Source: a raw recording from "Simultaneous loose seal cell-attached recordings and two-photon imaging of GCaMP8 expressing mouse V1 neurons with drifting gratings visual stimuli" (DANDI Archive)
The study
The authors express one of five green calcium sensors in layer 2/3 neurons of mouse primary visual cortex by AAV, and record one neuron's action potentials with a loose-seal pipette during two-photon imaging, to compare how quickly and sensitively each sensor reports spikes.

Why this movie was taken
It is one of many such recordings, not chosen for what it shows. Sensor here: XCaMP-Gf (brighter when calcium rises), in a lightly anaesthetised male Bl/6 mouse, logged depth 102 µm. Top panel: fluorescence, fixed contrast. Bottom: same field, smoothed change from each pixel's 25th percentile in this clip, black -11.4% to white +130.4%. The recorded pyramidal neuron is about 52% from the left and 83% from the top of each panel. Full-field gratings drift for 2 s every 4 s from 1.7 s (last from 57.7 s), directions in order: 135, 135, 315, 0, 225, 180, 0, 45, 225, 90, 135, 180, 45, 315, 45°. Imaged at 122 Hz, but 30 raw frames are averaged per frame (about 0.25 s), blurring fast changes. Motion-corrected by the authors; bleaching not corrected. Clip 0 to 59.53 s, an excerpt; 0.42 µm per pixel.

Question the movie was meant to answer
Does fluorescence in the recorded neuron, other cell bodies or neuropil change during the clip, and how does any change relate to spikes or gratings?

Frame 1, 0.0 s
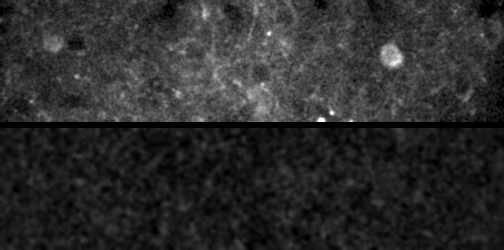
This is upper layer 2/3 of mouse visual cortex, where pyramidal cells and interneurons sit in a dense felt of dendrites and axons, the neuropil. Each action potential opens voltage-gated calcium channels; the calcium that enters binds the calmodulin part of XCaMP-Gf and brightens its GFP, then pumps and exchangers clear it. Many neurons in this area are known to prefer certain grating orientations or directions, so drifting gratings should recruit different cells in turn, while the pipette reports one cell's spikes independently.

At this moment, before the first grating, the tissue is near its resting calcium level: no soma or process stands out in the change map, including the recorded neuron, which is only a diffuse, modestly bright body against the neuropil. That argues against a strong calcium rise, but cannot rule out a single spike, whose small signal could be lost in the noise and averaging.

Some cells show a dim centre, as expected when the sensor is kept out of the nucleus. Two rounder bodies are filled throughout, one much brighter; probably they express heavily, with sensor in the nucleus, so their brightness need not mean activity. The small intense spots are perhaps sensor aggregates or autofluorescent deposits.

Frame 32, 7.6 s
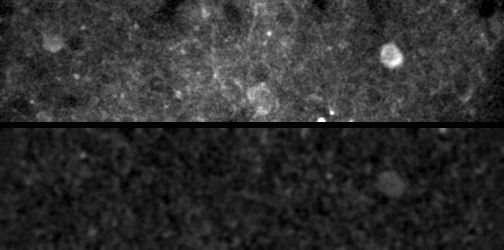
Individual neurons fire briefly and sparsely here, rather than the whole network together. An oblique process below the brighter filled body is already loaded at 0.7 s, before any grating, and again at 4.7 s, so it can fire without visual drive. At 2.5 s, during the first 135° grating, a previously faint cell left of centre lights up as a ring with a short process, as calcium fills cytoplasm around a sensor-poor nucleus. Its rise of about 40% has mostly gone one averaged frame later, suggesting a short burst. A curved neurite at lower right follows at 3.0 s.

A dendrite from the upper edge loads at 5.4 s, between gratings. With 135° repeated, the ring cell stays quiet while a cell beside the left filled body brightens at 6.4 s and a branched cell at the lower edge at 6.6 s. Trial-to-trial variability or spontaneous firing could explain this; two trials cannot establish tuning.

The brighter filled body rises by about a quarter near 4.9 s and again by 7.6 s, probably through calcium. The pipette logs only single spikes from the recorded neuron, at 0.6, 6.4 and 7.5 s, and its fluorescence does not rise clear of the noise. Neuropil rises by 8 to 9% within each grating, a weak visual drive being plausible, since V1 neuropil is known to follow gratings (PMC5519560).

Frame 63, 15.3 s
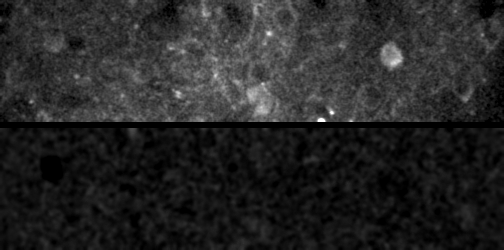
The recorded neuron fires its first two bursts of the clip. The pipette logs five spikes from 11.8 to 12.3 s, just after the 315° grating ends, and five from 14.2 to 14.5 s, half a second into the 0° grating. XCaMP-Gf rises by about 19% in the first, as a ring around a darker nucleus, and by about 39% at 14.5 s, falling close to baseline by 15.3 s. The same number of spikes packed more tightly probably lets calcium summate further. The first burst starts after the stimulus, so it looks spontaneous or an offset response; the second could be visually driven, but one trial cannot show it.

The dendrite from the upper edge loads at 14.3 s with the second burst, but stays quiet in the first, so it probably belongs to another cell.

The oblique process below the brighter filled body is loaded from 8.1 to 9.1 s, after the 135° grating, while that body is raised by up to 30%; the two may share a source. A process at the lower edge flashes at 8.4 s, and a curved process and spot at lower right at 11.6 s, late in the 315° grating.

The left filled body sinks to about a quarter below its baseline by 14.5 s. Its outline and the rest of the field hold still, so a slow fall in its own calcium is likelier than a depth shift.

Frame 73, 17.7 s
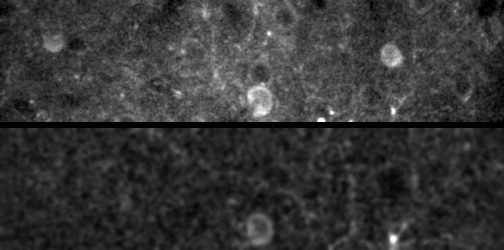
The recorded neuron fires again as the 225° grating begins. The pipette logs one spike at 16.9 s, with only a hint of fluorescence, then five from 17.7 to 18.0 s. In the averaged frame at 17.7 s XCaMP-Gf is already about 36% above baseline, stronger in a ring than over the nucleus, as expected when spikes let calcium into the cytoplasm first.

The spikes span the first 0.3 s of the grating, so an early visual response is possible, but a spontaneous or population event is a real alternative. The second is favoured by two thin, curved processes above and beside this cell, which are already loaded at 17.5 s, before the grating. They are probably dendrites or axons of co-active cells. Two isolated points, perhaps boutons or dendrite cross-sections, also flash at 17.2 s, and the oblique process at lower right is active from 16.2 s, after the 0° grating ended.

The left filled body climbs from about 22% below its baseline at 17.2 s to 16% above it at 17.7 s, and neuropil rises by about 10%. Both begin before the grating. The field does not move and no other structure changes as much, so rising calcium in that body is likelier than a depth shift.

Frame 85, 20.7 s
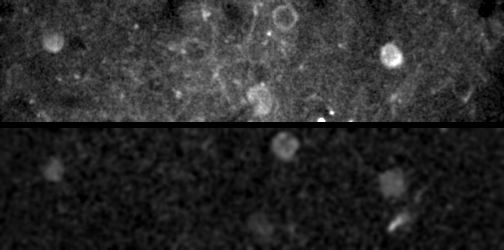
The recorded neuron fires twice during the 225° grating, eleven spikes in all. Its first five-spike burst lifts XCaMP-Gf to about 41% at 18.0 s, falling to about 10% by 19.2 s; five more spikes from 19.3 to 19.6 s bring it back to about 36%. The nucleus overtakes the rim at 18.2 s, suggesting calcium reaches it later and leaves more slowly. The decline after 20 s is slow because single spikes continue.

A cell beside the left-of-centre ring cell also fires twice, almost saturating the change scale at 18.4 and 19.4 s. The same thin process, reaching toward the left filled body, lights up with its soma both times, so it probably belongs to this neuron. The process at the left filled body peaks separately, at 18.0, 18.7 and 19.7 s. The curved processes reappear at 18.2 s and have almost gone by 18.7 s.

At 20.4 s, after the grating, a cell near the upper edge brightens as a clear ring, and the oblique process at lower right is active, so these look spontaneous or delayed.

The left filled body climbs to nearly 50% by 18.9 s and the brighter one to about 40% by 20.4 s. Their different onsets in a steady field point to separate, slow calcium rises. Nucleus-filled neurons expressing a related sensor are known to show abnormal calcium activity (PMC9699699).

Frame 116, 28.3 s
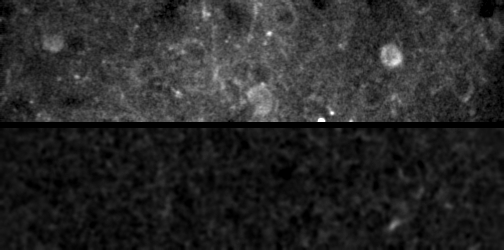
A thin, branching process at the right is briefly loaded with calcium during the second 0° grating. A spot near the lower edge flashes first, at 26.1 to 26.3 s; the upper bent path and its intense spot brighten at 26.8 s, 1.1 s into the grating, and the lower spot and a short process join again at 27.1 s. It has faded by 28.3 s. It could be an axon with boutons, or a dendrite whose spots mark where it dives through the focal plane. The first 0° trial showed no such response, so visual drive is unproven.

Earlier activity winds down. The upper ring cell loses its signal within a frame or two of 20.7 s, and the recorded neuron is close to baseline by 21.9 s. The pipette then logs only single spikes, at 23.0, 25.2, 26.7 and 28.0 s, followed by small rises of some 6 to 8% that would be hard to recognise alone. The five-spike response to the first 0° grating is not repeated: only one spike falls within this one.

Both filled bodies stay about a third above baseline until 21.6 to 22.6 s and settle by 23.4 s, much more slowly than the ring cell. The oblique process below the brighter one stays active until 21.6 s, so renewed firing may be holding up its calcium. The oblique process is weakly active again at 28.3 s, between gratings.

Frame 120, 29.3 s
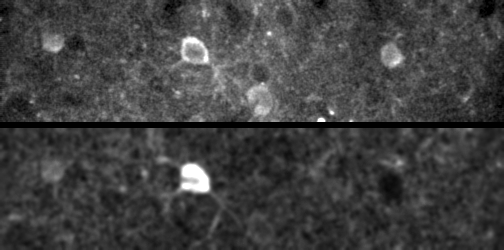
The ring-shaped cell left of centre fires what is probably a strong burst of spikes. It is quiet at 28.8 s, a ring about 30% above baseline at 29.0 s and beyond the top of the change scale by 29.3 s, so calcium builds within about half a second. The signal is strongest in the cytoplasm and weaker over the nucleus. Thin processes leaving its lower side brighten too, one of them forking; they are probably basal dendrites, loaded by back-propagating spikes.

This begins over a second after the 0° grating ended and before the 45° one starts, so it looks spontaneous or delayed rather than directly driven.

The recorded neuron is active at the same time. The pipette logs spikes at 28.6 s, two at 28.9 s and one at 29.3 s, and XCaMP-Gf outlines its soma, rising by about 22% at 29.3 s. Neuropil rises by about 18% and the left filled body climbs too, so this is a moment of wider co-activity between gratings. The brighter filled body stays near its baseline and only looks dark against the raised neuropil; its failure to join, in a field that does not move, argues against a depth shift.

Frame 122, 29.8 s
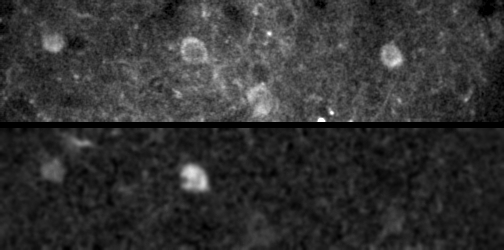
The bursting ring cell is now clearing its calcium. Its soma stays beyond the top of the change scale at 29.5 s, then drops by more than a third by 29.8 s while remaining well above baseline. Its basal processes fade sooner, weak at 29.5 s and lost by 29.8 s. Thin dendrites have more membrane per volume, so pumps probably empty them faster, although their weaker signal would also vanish into noise first. The nucleus lags: at 29.3 s the rim leads, by 29.5 s the two are nearly level, and at 29.8 s the nucleus is the higher, as expected if calcium enters it late and leaves slowly, though out-of-focus cytoplasm could contribute.

Two small points beside this cell fade after 29.5 s, and neuropil falls from about 17% to 6% above its baseline as the shared activity passes. A short process near the left filled body lights up at 29.5 s, before the grating, and persists, so it was not visually triggered.

The recorded neuron reaches about 23% at 29.5 s and 18% at 29.8 s, kept up by single logged spikes at 29.3, 29.5 and 29.8 s. The 45° grating starts only at 29.7 s, so most of this firing precedes it.

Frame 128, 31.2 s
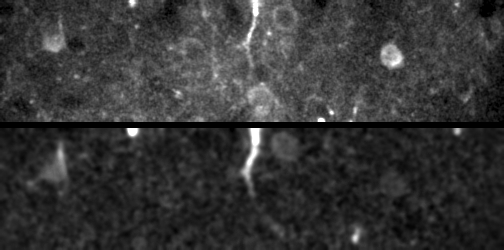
A dendrite entering from the upper edge becomes heavily loaded with calcium within about a quarter of a second. It is barely traceable at 31.0 s, yet at 31.2 s its upper stretch exceeds the change scale and the signal tapers past a kink. Spikes back-propagating from a cell outside the field, or a local dendritic spike, could explain this. The sudden change along one branch makes a depth shift unlikely. The same branch loaded more weakly at 5.4 s, between gratings, and at 14.3 s, during a 0° grating, so although the 45° grating has been on for 1.5 s, visual drive is unproven.

Co-active elements join: a spot at the upper edge has been intense since 30.3 s, a process beside the left filled body brightens from 31.0 s, and a short lower-right process appears at 31.2 s. The ring cell next to the dendrite rises by about a third.

Meanwhile the bursting ring cell has fallen to about a fifth of its peak by 30.5 s, a second later. The recorded neuron decays from its earlier spikes and adds about 5% with a single logged spike at 31.2 s, too little to recognise alone. Neuropil is modestly raised from 30.5 s, by about 10%.

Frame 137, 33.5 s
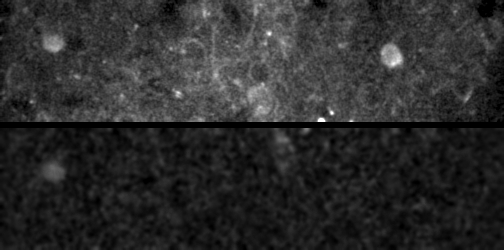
The loaded dendrite holds its calcium for three averaged frames and then empties quickly. Its upper stretch is beyond the change scale from 31.2 to 31.7 s, falls to about 58% at 32.0 s and is nearly lost by 32.5 s. The hold suggests repeated spikes or a short dendritic plateau of well under a second, with entry ending near the offset of the 45° grating at 31.7 s. At 31.5 s a faint tail continues past the kink and along the margin of the recorded neuron. It probably vanishes first because its signal was weakest and small branches clear calcium quickly. Averaging hides the direction of spread.

The recorded soma stays within 10% of baseline and falls, and the pipette logs no spike after 31.2 s, so this dendritic event is not driven by that cell.

A curved process and nearby spot at lower right flash at 32.0 s, just after the grating, and are gone by 32.5 s. Several other fine processes flicker at 32.7 s, with neuropil briefly raised by about 10%. The left filled body peaks near 50% at 32.0 s and is still a third above baseline at 33.5 s, long after its process faded. The brighter one peaks at 31.7 s and settles by 32.5 s. Their separate time courses in a steady field favour calcium over focus, slow nuclear clearance being one possible cause.

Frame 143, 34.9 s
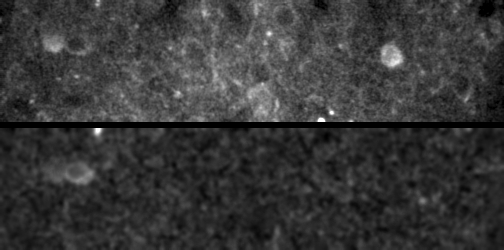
The ring-shaped cell beside the left filled body begins firing, probably a short burst. Its cytoplasm is dark at 34.7 s, and by 34.9 s XCaMP-Gf outlines a sensor-poor nucleus, about 43% above baseline, so calcium rose within about one averaged frame. An intense spot at the upper edge lights up in the same frame. The two also brightened together at 6.4 s, so the spot may be a dendrite of this neuron or of a regular partner, although no connection is visible.

This comes 1.2 s into the second 225° grating. The ring was silent throughout the first 225° trial and fired to 135° at 6.4 s, so nothing yet shows tuning to 225°.

The recorded neuron, which fired eleven spikes in the first 225° trial, fires none in this one so far and shows no rise. That favours a spontaneous origin, or highly variable drive, for its earlier response. A short process along its margin brightens at 34.9 s and could contaminate its signal.

The left filled body declines slowly, still about 30% above baseline at 34.9 s. Neuropil climbs from about 2% to 12% during the grating, which suggests weak, diffuse recruitment that few somata reveal.

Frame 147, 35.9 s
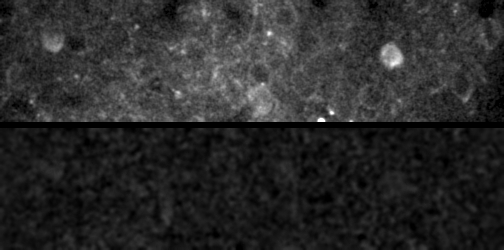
The ring-shaped cell's calcium event ends almost as soon as it appeared. Its cytoplasm is bright at 34.9 s, but by 35.2 s only a faint patch remains on one side, and this is lost by 35.4 s. Firing therefore did not continue through the last half-second of the 225° grating. A few spikes are probably enough to explain it, with calcium quickly extruded and this fast sensor releasing it. The upper-edge spot collapses in step, consistent with co-activity or even the same neuron, though no link is visible.

The left filled body stays about a quarter above baseline to 35.7 s and drops to about 11% by 35.9 s, outlasting its neighbour; slow nuclear clearance could explain the difference. A faint oblique process above the recorded neuron shows at 35.4 s only, too weak to interpret.

The recorded neuron shows no rise and the pipette logs no spike during this grating. Neuropil, raised by about 10% during the grating, falls back to near baseline by 35.9 s, just after it ends. Blood-vessel shadows change little while brighter tissue changes in proportion, so less neuropil activity is likelier than lost stimulus light.

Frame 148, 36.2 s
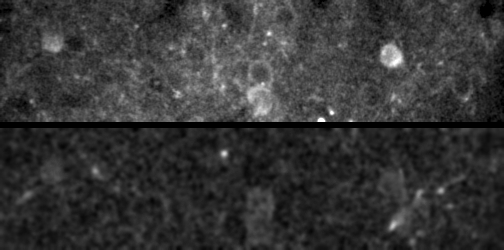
Half a second after the 225° grating ended, several fine processes become loaded with calcium within one averaged frame. The strongest signal is an oblique, beaded path below the brighter filled body, with bright swellings and a thin stretch continuing up and to the right. It could be an axon with boutons, or a dendrite weaving through the focal plane. An oblique process in this region was also active after earlier gratings and before the first, so spontaneous firing is at least as plausible as an offset response. An isolated point above and left of the recorded neuron, and short processes near the left filled body, brighten together with it.

The recorded neuron takes part with two spikes, logged by the pipette at 36.0 s, and its XCaMP-Gf signal rises by about 20%. The ring-shaped cell directly above it rises by about as much, probably with a few spikes of its own. Both filled bodies gain some 16%, and neuropil about 8%. No landmark moves, so this looks like a brief shared bout of firing rather than a depth shift.

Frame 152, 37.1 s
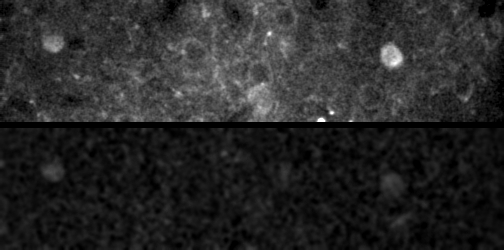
The oblique process below the brighter filled body is winding down from a longer calcium event. Its far beads and thin stretch are lost by 36.4 s, but the lower end and one swelling stay bright to 36.7 s, when a short side branch also appears, and little remains at 37.1 s. This outlasts most fine-process flashes here, so further spikes probably kept calcium entering. All this falls between gratings, so direct visual drive is unlikely.

The recorded neuron has fallen to about 12% at 36.4 s and 5% at 36.7 s, the quick decay expected after just two spikes with none following. The ring cell above it stays raised until 36.7 s, so it probably kept firing longer; the two neighbours are not simply sharing one signal.

The brighter filled body follows the oblique process, strongest at 36.4 to 36.7 s at about 37% and fading to 19% by 37.1 s, as it did after 8 s and 20 s. The process may belong to it, or they share input. The left body holds at 20 to 30%. Neuropil settles to baseline by 37.1 s with no grating change, fitting the end of a spontaneous bout.

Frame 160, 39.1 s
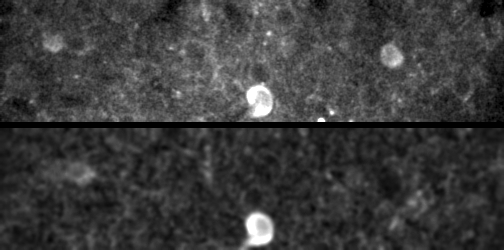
The recorded neuron now fires a strong burst, by far its largest calcium signal so far. Two logged spikes at 38.1 s lift XCaMP-Gf by some 15%. Thirteen spikes then follow from 38.9 to 39.3 s; the soma is only about 19% raised at 38.9 s but averages about 114% at 39.1 s, with cytoplasm beyond the top of the change scale around a dimmer nucleus. Most of the calcium therefore entered within about one averaged frame, at some 30 spikes per second. A short process leaving its lower left side brightens too, probably a proximal dendrite loaded by back-propagating spikes.

The burst begins 1.2 s into the only 90° grating so far. Visual drive is plausible, but one trial cannot separate it from spontaneous firing.

The ring cell directly above stays dark, so a depth shift cannot explain the rise. Co-activity is wider, though: the ring cell beside the left filled body rises by about 43%, a vertical process left of centre and lower-right processes brighten weakly, and neuropil rises by about 13%. The brighter filled body stays near its baseline and only looks dark against this raised surround.

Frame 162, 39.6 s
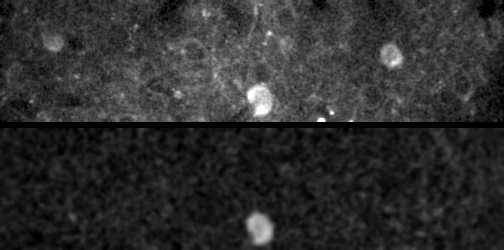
The recorded neuron's burst peaks and then winds down, while calcium appears to spread from its cytoplasm into its nucleus. At 39.1 s the change was strongest in the rim; by 39.4 s nearly the whole soma exceeds the change scale, and by 39.6 s both have fallen, with the nucleus slightly higher than the rim. Delayed nuclear entry and slower nuclear clearance would explain this, as in the earlier bursting ring cell and in this neuron's own weaker burst at 17.7 to 18.2 s, although out-of-focus cytoplasm could contribute.

The process at its lower left stays loaded to 39.4 s and is lost by 39.6 s, before the soma, consistent with rapid extrusion from a thin dendrite. The thirteen logged spikes end at 39.3 s, and the fluorescence starts to fall in the next frames, before the 90° grating ends at 39.7 s. This burst therefore stopped before stimulus offset, rather than because of it.

The weak co-activity also ends: the ring cell beside the left filled body is quiet by 39.4 s, the vertical and lower-right processes by 39.6 s, and neuropil settles from about 10% to 3%, most simply through quieter activity.

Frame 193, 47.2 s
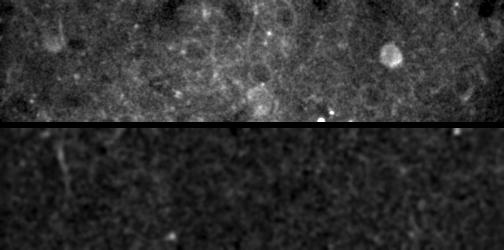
The recorded neuron clears the calcium from its 90° burst, but not in one smooth decay. Three more spikes logged at 39.8 s, just after the grating ends, hold it at 65 to 72% until 40.1 s; it then falls to about 12% by 41.3 s. Scattered single spikes add small bumps: to about 22% at 41.6 s after the spike at 41.5 s, 17% at 44.3 s after two at 43.8 and 44.2 s, and 11% after one at 45.5 s. It fires no spike during the third 135° or the 180° grating after 45.7 s, apart from isolated ones around them.

Activity passes to other cells. The ring cell left of centre rises by about 23% at 42.1 s, 0.4 s into the third 135° grating, and has settled by 43.0 s. It lit in the first 135° trial too, giving visual drive some support, but its quiet second trial and its burst between gratings leave tuning open. The ring cell beside the left filled body rises by about 29% at 43.5 s, late in the same grating.

The left filled body falls to baseline at 42.1 s and returns to about 25% from 42.6 to 44.0 s, so it shows repeated slow activity rather than one decay. The process beside it loads at 46.2 and 47.2 s, during 180°, with isolated points that are probably dendrites or boutons. Neuropil rises by about 10% at 42.5 s, within the 135° grating.

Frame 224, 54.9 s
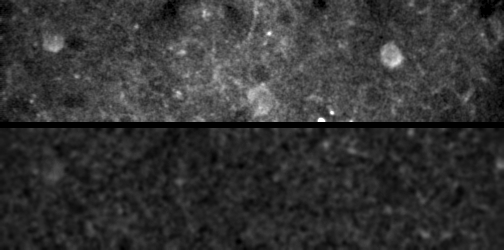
The recorded neuron fires two small bursts. The pipette logs four spikes from 53.5 to 53.7 s, and XCaMP-Gf rises by about 33% at 53.6 s around a dimmer nucleus; two more at 54.5 s give about 27%, fading to 14% by 54.9 s. The process at its lower left brightens with the first, as at 39.1 s, supporting its identity as this cell's dendrite. The ring cell above stays dark, so focus is an unlikely cause. The first burst starts before 315° onset at 53.7 s, too early for visual drive, which shows that this cell does not need a 90° grating to burst. A short process to its right is co-active.

Earlier, the curved lower-right process and its neighbouring spot load strongly at 48.0 s, just after the 180° grating ends, much as they did after the 45° grating at 32.0 s. Both filled bodies then climb from about 48.2 s to some 40% at 49.7 s, with several fine processes at the peak. The climb starts well before the 45° grating, so it is not stimulus-triggered, and it has largely faded by 51.2 s. The brighter body rises again at 52.4 s, together with the oblique process below it.

The dendrite loaded during the first 45° trial is silent throughout the second, so reliable 45° drive gains no support.

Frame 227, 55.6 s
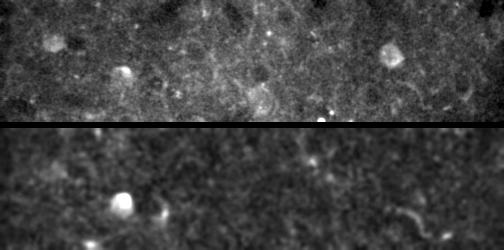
A cell body below and to the right of the left filled body begins what is probably a strong burst of spikes. XCaMP-Gf is near baseline there at 55.1 s, about 32% up at 55.3 s and beyond the change scale by 55.6 s. Its signal fills the soma but is strongest in a cap on one side, probably where cytoplasm is thickest beside an off-centre nucleus.

Other elements join. A crescent-shaped process beside this cell is already loaded at 55.3 s, so it may belong to another neuron. A curved lower-right process and a spot near its end also rise from 55.3 s, 1.6 s into the second 315° grating. The same pair brightened 1.9 s into the first 315° trial, which modestly supports visual drive, though it also fired during 135° at 3.0 s and just after the 45° and 180° gratings at 32.0 and 48.0 s.

The recorded neuron fires one logged spike at 55.4 s and holds near 15%, a change too small to recognise as a spike from fluorescence alone. Neuropil rises to about 18% at 55.6 s, one of its two highest levels of the clip, so this is a moment of widespread activity rather than one cell acting alone.

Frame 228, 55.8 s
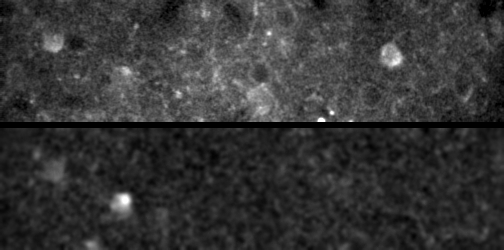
The bursting cell is already clearing its calcium, so its firing probably slowed or stopped close to the end of the 315° grating at 55.7 s. At 55.6 s most of its soma was very bright; by 55.8 s only a small core of the cap is near the top of the change scale, while the rest falls to a moderate level. The cap probably lasts longest because it began with the most calcium-bound sensor.

Finer structures lose their signal sooner: the crescent-shaped process leaves only a faint trace, and the curved lower-right process, the spot near its end and the scattered points have sunk close to the background. Fast extrusion from thin processes would explain this. Neuropil falls with them, from about 18% to 9%, as the shared bout of activity ends.

The left filled body eases only from about 45% to 38%, much more slowly than the bursting cell. The recorded neuron falls to about 7% with no new spike logged.

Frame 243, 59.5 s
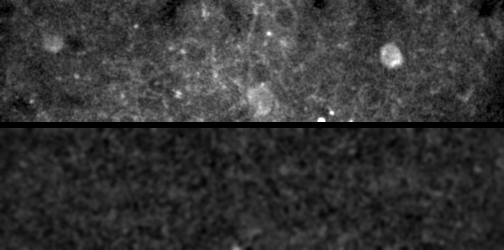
The recorded neuron fires a last spontaneous group of spikes before the third 45° grating. The pipette logs three at 56.8 s and two at 57.3 s, and XCaMP-Gf rises by about 34% at 56.8 s, first as a ring, and again to 30% at 57.3 s. A spike at 58.2 s and two at 59.4 s, within the grating, add only small rises, leaving it about 17% up at 59.5 s.

The bursting cell has fallen to about 18% by 56.6 s, a second after its peak, in keeping with the brief events in other cells. The curved lower-right process and its spot flash once more at 56.1 s.

The brighter filled body climbs to about 52% at 57.8 s and drops to about 20% by 58.8 s. The process beside the left one loads at 57.8 to 58.1 s, and that body then fades. These peak and fall on their own while the rest of the field stays put, so they are likelier to be calcium than a focus shift.

During the grating, a small spot right of the brighter body flashes at 58.3 s, probably a bouton or dendrite segment, and neuropil stays about 10% raised. The dendrite loaded in the first 45° trial shows no comparable event, further weakening reliable 45° drive. Across the clip, strong firing is sparse and often falls between gratings.

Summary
Spikes open calcium channels in these layer 2/3 neurons. Calcium binds XCaMP-Gf and brightens it, then extrusion and sensor unbinding restore the baseline. Activity was sparse and brief: single cells and fine processes lit up against neuropil that changed by at most about 18%. A ring-shaped cell left of centre brightened at 2.5 s and probably burst strongly at 29.0–29.5 s, between gratings. A cell beside it fired at 18.4 and 19.4 s, an upper ring cell at 20.4 s, the ring cell beside the left filled body at 34.9 s, and another soma peaked at 55.6 s. A dendrite from the upper edge was heavily loaded from 31.2 to 31.7 s.

The recorded neuron's fluorescence followed its logged spikes: bursts near 11.8, 14.2, 17.7, 19.3, 38.9, 53.5 and 56.8 s each gave a clear rise, the largest (about 127%) at 39.4 s after thirteen spikes. Most somatic signals faded within one to two seconds, and thin processes often sooner. The two filled bodies rose and fell over several seconds in a field that did not move, so this is probably slow calcium in those cells rather than focus.

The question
Yes, fluorescence changes in the recorded neuron, in other somata, in fine processes and weakly in neuropil. For the recorded neuron the link to spikes is direct. Isolated spikes changed its averaged signal by about 6%, barely above noise; two spikes gave roughly 8–18%, four or five about 20–40%, and thirteen about 115%. Averaging still hides single-spike timing, and missed isolated spikes are known to be common in population-style imaging with related sensors (PMC8060029).

The link to gratings is weak. About 84 spikes were logged, 45 during gratings and 39 between them, in nearly equal total time. Thirteen fell late in the only 90° grating, after two earlier in it, so a visual response there is possible but unreplicated. Eleven spikes in the first 225° grating became none in the second, and five in the first 0° grating became one. Several bursts, at 11.8, 53.5 and 56.8 s, began outside gratings. Neuropil was on average about 4% higher during a grating than just before it, in 13 of 15 trials, a modest tendency that agrees with driven neuropil in other V1 recordings (PMC5519560), but its two highest levels came at 29.3 s, between gratings, and at 55.6 s.

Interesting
First, the signal over the nucleus lagged the rim and then outlasted it in the ring cell (29.3–29.8 s) and in the recorded neuron (17.7–18.2 s, and 39.1–39.6 s). The 17.7 s burst did not saturate, so clipping is not the whole explanation. Late nuclear entry would matter for gene regulation, but cultured hippocampal neurons showed no measurable delay at the nuclear envelope (PMC1950097), so diffusion, sensor kinetics or out-of-focus cytoplasm may contribute. I am moderately sure; full-rate traces and a nucleus-targeted sensor would test it.

Second, one dendrite loaded beyond the change scale for about 0.75 s at 31.2 s without a visible parent soma firing. It also loaded with the recorded neuron's burst at 14.3 s, but stayed silent during that cell's thirteen-spike burst, so it probably belongs to another neuron. It could carry back-propagating spikes or a local dendritic spike; imaging it with its soma would distinguish these.

Third, the two filled bodies changed slowly by up to about half, sometimes with neighbouring processes: the oblique process and the brighter body rose together near 4.7, 8.4, 20.4, 36.5 and 52.4 s. They may be heavily expressing neurons with sensor in the nucleus and altered calcium handling, as reported for a related sensor (PMC9699699). Confidence is low; recording from such a cell, with a calcium-insensitive red marker, would help.

